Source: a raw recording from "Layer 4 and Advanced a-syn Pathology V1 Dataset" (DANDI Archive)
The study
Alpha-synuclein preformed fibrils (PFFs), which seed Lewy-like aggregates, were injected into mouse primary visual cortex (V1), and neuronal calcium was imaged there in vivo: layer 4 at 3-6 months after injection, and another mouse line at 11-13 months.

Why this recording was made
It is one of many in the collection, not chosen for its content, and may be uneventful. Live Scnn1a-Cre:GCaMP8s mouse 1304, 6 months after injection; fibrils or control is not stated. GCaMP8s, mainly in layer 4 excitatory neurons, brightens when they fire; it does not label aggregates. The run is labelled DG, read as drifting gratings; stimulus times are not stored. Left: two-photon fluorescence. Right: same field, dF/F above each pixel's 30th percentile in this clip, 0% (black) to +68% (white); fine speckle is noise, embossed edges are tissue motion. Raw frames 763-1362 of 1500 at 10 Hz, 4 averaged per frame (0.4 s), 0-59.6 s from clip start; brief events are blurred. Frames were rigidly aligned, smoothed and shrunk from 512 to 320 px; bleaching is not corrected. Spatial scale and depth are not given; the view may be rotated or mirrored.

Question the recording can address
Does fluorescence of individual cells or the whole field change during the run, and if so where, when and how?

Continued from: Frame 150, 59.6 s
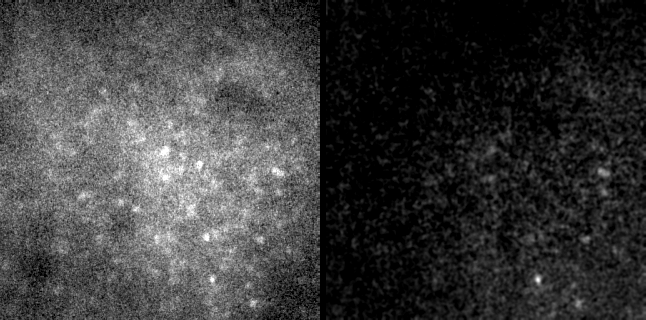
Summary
Layer 4 excitatory neurons receive thalamic visual drive, excite one another under local inhibition, and pass activity mainly to layer 2/3. Spiking admits calcium, which GCaMP8s reports. Over this minute, activity was sparse and changed hands: a few cells rose at a time while most stayed near rest. An adjacent pair flared, peaking near 2.0 s, and faded by 4.4 s. Cells then took turns, including one near 8.8 s, one beyond the vessel shadow at 14.4-20 s, one in the lower corner opposite the vessel peaking at 20.8 s and a flank cell flashing at 24.0 s. One vessel-side flank site brightened in separate bouts, near 11-15, 31, 39.6, 54-55 and 58.4 s. Few transients were convincing from 25 to 33 s; several cells then peaked in turn at 39-42 s. From about 42 s, a central neuron and one below the central cluster stayed raised for seconds, probably through repeated spiking. Activity then moved to a vessel-side pair and to a lower-field cell still brightening at 59.6 s. Diffuse signal repeatedly swelled and fell by 10-20%, often within a second, mostly as one pattern shared by the whole field.

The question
The movie answers it partly. Individual cells do change: the clearest are the early pair, the beyond-vessel and lower-corner cells (18.4 and 20.8 s), the flank cell at 24.0 s, the central cell and the one below the cluster, and the lower-field cell at 59.2-59.6 s. Signals last from under a second to ten seconds, at scattered sites. The whole field also changes, with its lowest points near 10.0, 26.0, 46.0 and 50.0 s, 14-18% below its median. One near-uniform pattern carries about 83% of the diffuse variance, and the pattern of resting cell bodies is almost identical in bright and dim moments, so axial movement is probably a small part. Neuropil in mouse V1 is coherent over at least 200 micrometres (PMC5519560), making shared neuropil activity a good candidate, but blood-volume changes alter two-photon fluorescence without any change in activity (PMC12119086), and light yield cannot be excluded. Similar swings in spontaneous runs from this dataset mean they are not proof of grating responses. Without stimulus times or known treatment, the movie cannot show grating responses or an alpha-synuclein effect.

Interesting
1. The central cell and the one below the cluster stayed raised for much of 42-52 s, far longer than one burst should last. This could mean repeated drive, raised excitability or poor calcium clearance. I am moderately sure of activity and unsure of cause, because the resting pattern also drifts slowly over the minute and a slow focus shift could contribute. Faster volumetric imaging with a calcium-independent reference label, or targeted recording, would test it.

2. Those two cells overlapped for seconds but not in step: the central one jumped at 42.0 and 46.4 s, while the other climbed gradually to 48 s and declined sooner. This could mean partly shared drive with separate firing. Confidence is low, given few events and swings of the haze beneath them that can pass for joint dips. Correlations across the full session after neuropil correction, with and without gratings, would test it.

3. Diffuse signal sometimes leaned toward opposite flanks, at 20.4 and 23.2 s for example. Regional neuropil waves linked to arousal, uneven blood-vessel effects or slight tilt are all possible; cells hardly change focus with the lean. I am fairly confident of the pattern, not its cause. Running, pupil and reference-label recordings would separate them.

